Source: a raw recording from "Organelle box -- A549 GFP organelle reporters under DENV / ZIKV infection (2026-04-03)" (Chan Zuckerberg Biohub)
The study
Live A549 human lung adenocarcinoma cells, each well carrying one GFP-tagged organelle marker, were imaged in 3D every 6 h on a spinning-disk confocal in two uninfected wells, a Dengue-virus well and a Zika-virus well. With this marker there are 14 uninfected, 9 Dengue and 9 Zika fields.

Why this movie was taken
It is one uninfected control field, from well B5, for comparison with infected wells; it was not chosen for what it shows. Left: GFP-tagged GOLGA2, a Golgi marker, as a maximum projection that may not span the cells' whole depth, with gamma 0.7 and fixed contrast; the brightest parts can saturate. Right: label-free phase of the same field, one plane, reconstructed from brightfield. There are four frames, at 0, 6, 12 and 18 h after the first; scale 0.352 µm per pixel. Filming began a few hours after virus was added to the infected wells. No nuclear, membrane or infection channel is shown. Cells can move, divide or detach unseen between frames. Bleaching, drift and focus are uncorrected, and fields of one well may overlap.

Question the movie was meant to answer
Without virus, what do the Golgi marker's distribution and brightness, and the cells' number and shape, look like over 18 h?

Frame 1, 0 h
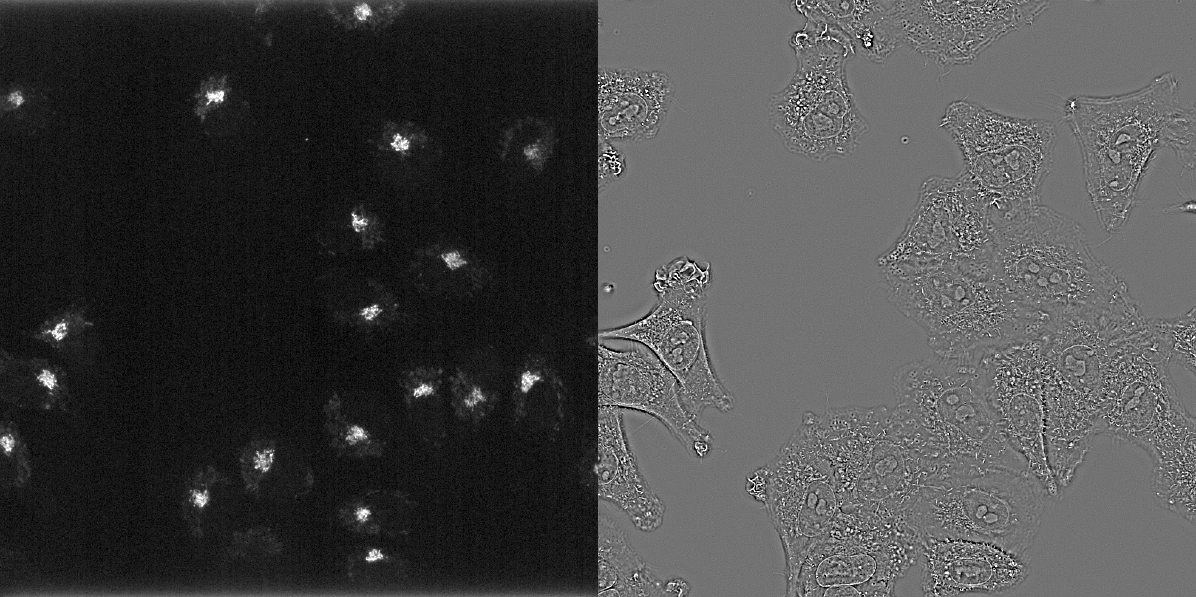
These A549 lung adenocarcinoma cells carry GFP-tagged GOLGA2 (GM130), a matrix protein of the cis-Golgi. From other work, it helps tether vesicles arriving from the ER and link stacks into a ribbon, while microtubules and dynein gather that ribbon near the centrosome. Mitotic kinases normally dismantle the ribbon, and daughter cells rebuild it. Dengue and Zika particles assemble at the ER and mature through the Golgi, so this uninfected field shows how much the organelle changes without virus, through division, migration and crowding alone.

The cells now look like a healthy interphase culture. About nineteen have a compact, bright Golgi beside the nucleus, and the close-up resolves it into tangled short strands, as expected of a linked ribbon. The faint surrounding haze could be GOLGA2 on peripheral membranes, a cytosolic pool or autofluorescence. One cell near the lower edge shows only weak, diffuse signal; low expression, a dispersed Golgi or one outside the projected depth could all explain it.

Most cells are flat and well spread, with clear nuclei and prominent nucleoli. They form a loose island with open substrate around it, so they have room to move and divide. Cells at free edges are more angular, some with ruffled or tapering ends that suggest active migration. No cell is clearly in mitosis.

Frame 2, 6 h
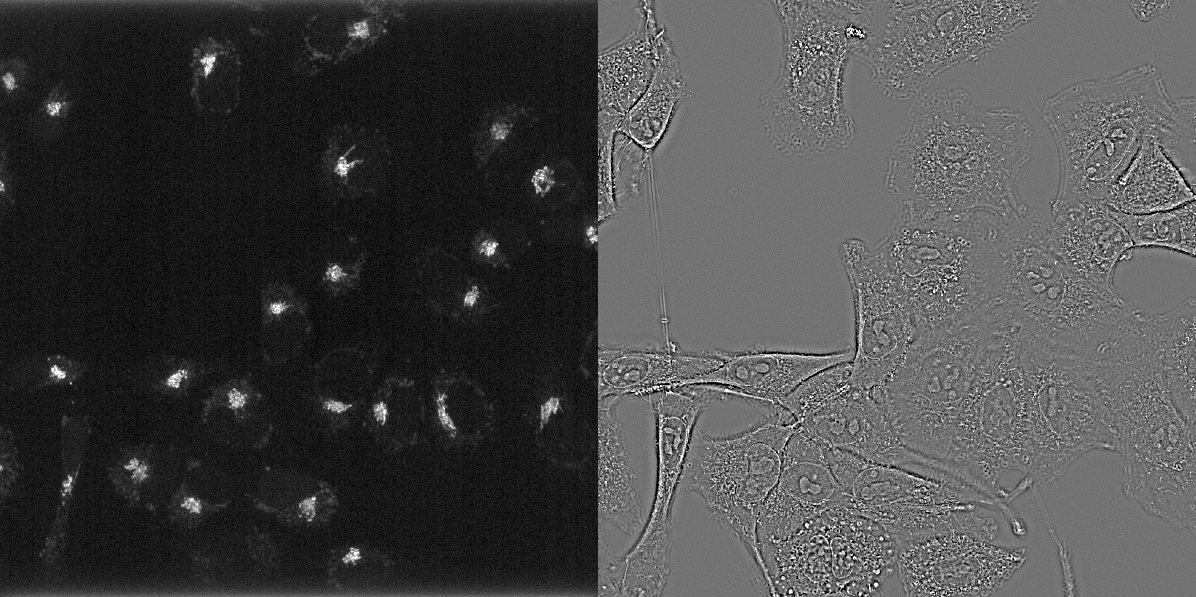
Without virus, the cells keep a gathered Golgi while they migrate, elongate and crowd together. Roughly 24 compact Golgi are now visible, up from about nineteen. Unseen divisions and cells entering the field could both contribute, and six hours between frames is too long to separate them. Spindle-shaped cells now bridge the gap between the island and the cells at the field's edge, and one long thin strand across open substrate is probably a retraction fibre or trailing process.

The ribbon itself is being remodelled rather than broken up. One Golgi curves along its nucleus, another sends out two arms, and in a narrow spindle cell it lies stretched along the cell's axis. Microtubule-based pulling and changing cell shape probably drive this. A ring-like Golgi with an open centre belongs to a thick, wedge-shaped cell with drawn-in edges and no distinct nucleoli, so a stage close to division is possible there. The faint haze traces nuclear outlines in several cells, consistent with perinuclear membranes.

The weak, diffuse signal near the lower edge persists, now as two faint patches on opposite sides of a densely granular cell. It may have two nuclei or be two overlapping cells, so recent division is possible; storage vesicles or stress could explain the granules. Abnormal-looking Golgi signal can therefore occur without infection.

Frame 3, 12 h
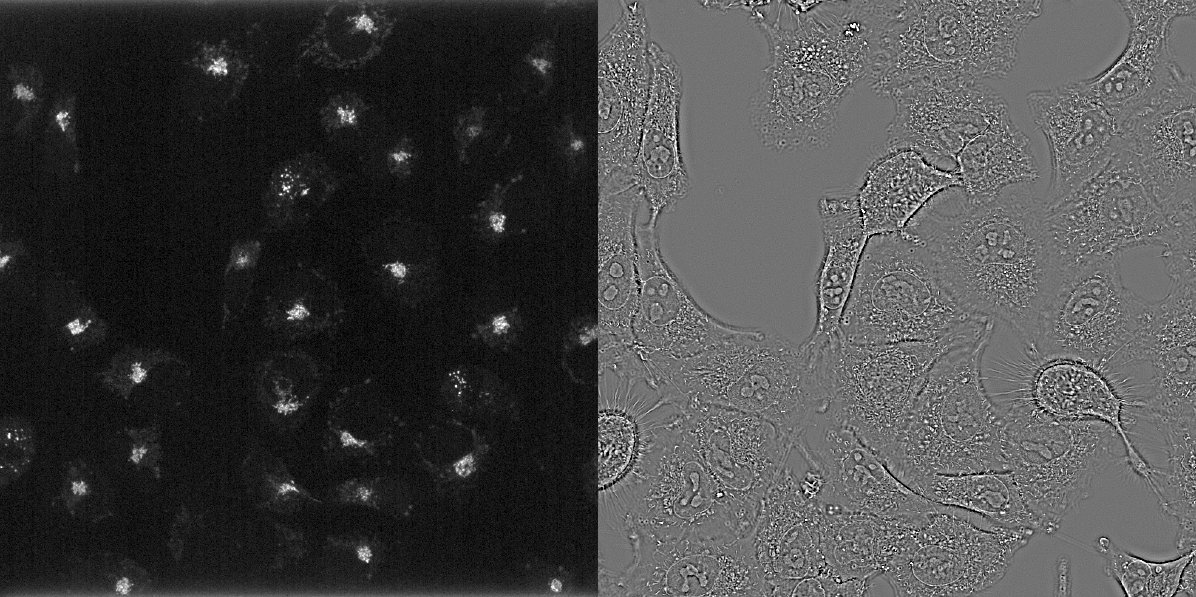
Three cells now have a scattered Golgi, most likely because they are in or entering mitosis, while nearly all the rest keep a gathered one. In each, GOLGA2 lies in about ten scattered bright puncta, and the same three cells have drawn in their edges. Two are rounded and bristling with retraction fibres, adhesive threads left as a cell pulls inward, and their puncta form two groups, as Golgi remnants near spindle poles might; the third is thick and contracted at the island's free edge. From other work, the ribbon is cut into separate stacks in G2, and GOLGA2 phosphorylation by CDK1 then reduces vesicle tethering (PMC9263219, PMC6754406). Without a chromosome marker, the stage is unproven, and Golgi reassembly after division or stress-related rounding remains possible. In one flat cell, looser strands reach from the Golgi across a granular nucleus without distinct nucleoli, perhaps the start of unlinking.

Roughly 28 compact Golgi are visible, up from about 24. Several pairs of small neighbouring cells lie where single broad cells were, probably daughters of unseen divisions. In one pair both have weak, diffuse signal and lie where the granular, low-signal cell was, so the dim state was probably inherited. The typical compact Golgi is about a fifth dimmer than at 6 h; sharing between daughters and bleaching could each contribute. Scattered Golgi alone cannot signify infection.

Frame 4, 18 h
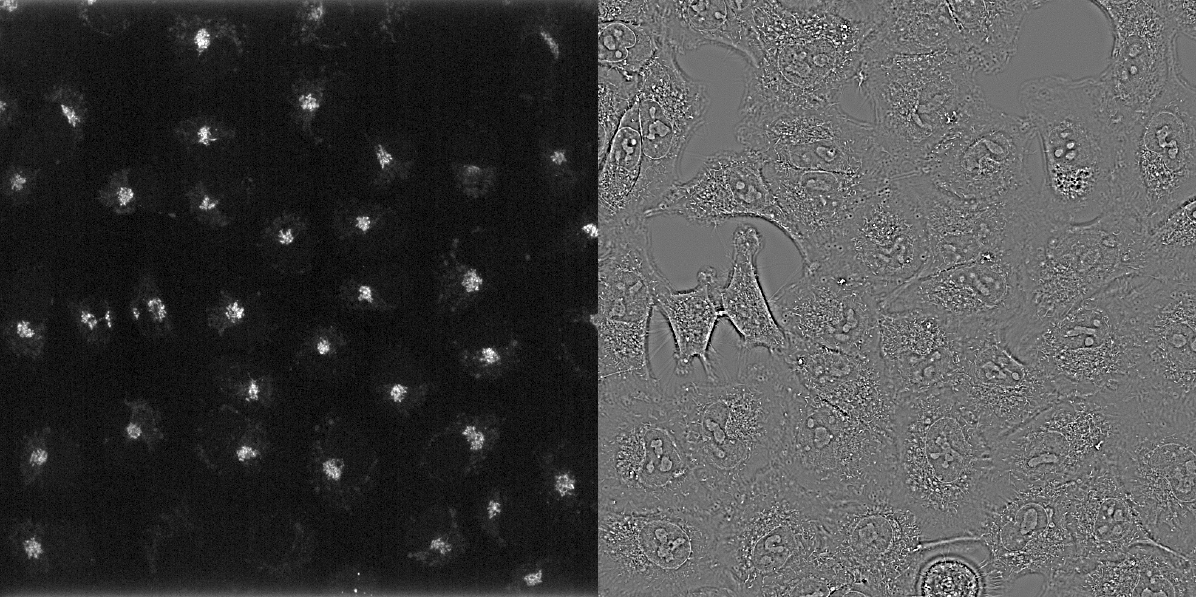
Without virus, at least one cell has divided and its daughters are rebuilding their Golgi. Two small cells in the remaining gap are still joined at a dark-edged point, probably the midbody, and GOLGA2 forms a larger cluster in each, plus a smaller one facing the bridge. In other cultured cells, each daughter likewise reforms two Golgi elements during cytokinesis, one near the midbody and one near the centrosome (PMC5879097). The mother cannot be identified.

None of the three scattered Golgi remains in its former place, and compact ones now lie nearby. That fits mitotic unlinking followed by reassembly, although cells moved too far to match. A new round cell, cut by the lower field edge, shows only a few puncta, consistent with mitosis.

Compact Golgi now number about 34, up from roughly 28, and spreading cells have closed most gaps. The typical Golgi is no dimmer than at 12 h, but it holds about a quarter less signal than at 0 h. Two neighbouring cells near the lower edge still show only weak, diffuse signal, probably the same low-expressing pair. A third dim cell, with dark granules packed beside its nucleus, lies where a brighter cell was at 6 h, so inborn low expression is less likely there. Dim signal, like scattering, is part of the uninfected baseline.

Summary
The Golgi of these uninfected A549 cells is a gathered organelle that is taken apart and rebuilt as cells divide. From other work, GOLGA2 helps link cis-Golgi stacks, microtubules and dynein gather them near the centrosome, and mitotic kinases undo the linkage. At 0 h, about nineteen flat cells, most in a loose island, each hold a compact Golgi beside the nucleus. By 6 h, cells have moved into open substrate and some Golgi have become curved, branched or stretched, probably because of microtubule pulling and changing cell shape. At 12 h, three contracted or rounded cells carry scattered puncta, most likely mitotic unlinking, while nearly all other Golgi stay gathered. At 18 h, two small cells joined at a probable midbody each show a large and a small Golgi cluster, consistent with late division. Another round cell, with only a few puncta, is probably in mitosis. A low-signal cell is replaced by two low-signal cells by 12 h, probably its daughters. Division and migration have nearly closed the layer, with about 34 compact Golgi in view.

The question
Partly answered. Without virus, most cells keep one compact, bright, perinuclear Golgi in all four frames. Clear scattering is confined to a few cells (three at 12 h, one at 18 h), all rounded or contracted. Compact Golgi rise from about 19 to 24, 28 and 34, a rough guide to cell number because dim cells are missed and cells cross the field edges. Cells change from loosely spread over about 60% of the field, with some spindle forms at 6 h, to a nearly continuous flat layer covering about 95% at 18 h. The typical Golgi loses about a quarter of its signal, mostly between 6 and 12 h, and covers slightly less area (roughly 35 to 29 µm²). Three other uninfected fields, from this well and another, also end dimmer per Golgi, by about 17 to 46%, so modest dimming is not a sign of virus. Sharing of Golgi between daughters, crowding, bleaching and focus cannot be separated, and saturation, greatest at 0 h, makes the loss a minimum. These few fields cannot show the full normal range or any viral effect.

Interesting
1. The joined daughters at 18 h each have a smaller Golgi cluster facing the bridge. This could be the midbody-side element of the paired Golgi described in cytokinesis (PMC5879097), perhaps supplying membrane for abscission. A joined pair in another uninfected well also has small clusters near its bridge. I am fairly confident of late division, but not of that function. Imaging every few minutes with tubulin and a secretory cargo would test it.

2. The contracted cell at the island's edge at 12 h has scattered GOLGA2 but is not fully round. Its Golgi may unlink before rounding is complete, or may still be reassembling after division; stress is another possibility. A flat cell in the same frame, with a partly loosened Golgi and no distinct nucleoli, would fit early unlinking. Confidence is low to moderate. A chromatin marker and faster imaging would give the order.

3. At 18 h, a cell near the free edge has dark granules packed beside its nucleus, where its Golgi signal is unusually dim and diffuse. The cell in that place at 0 and 6 h had more than twice the signal; the drop came by 12 h, before the dense granule cluster appeared. It is probably the same cell, or one daughter of an unseen division, which would halve its Golgi. Lysosomes or lipid droplets crowding the Golgi cannot then explain the initial drop, though they could spread what remains. Confidence is low. LysoTracker, a lipid dye, a second Golgi marker and continuous tracking would distinguish these.

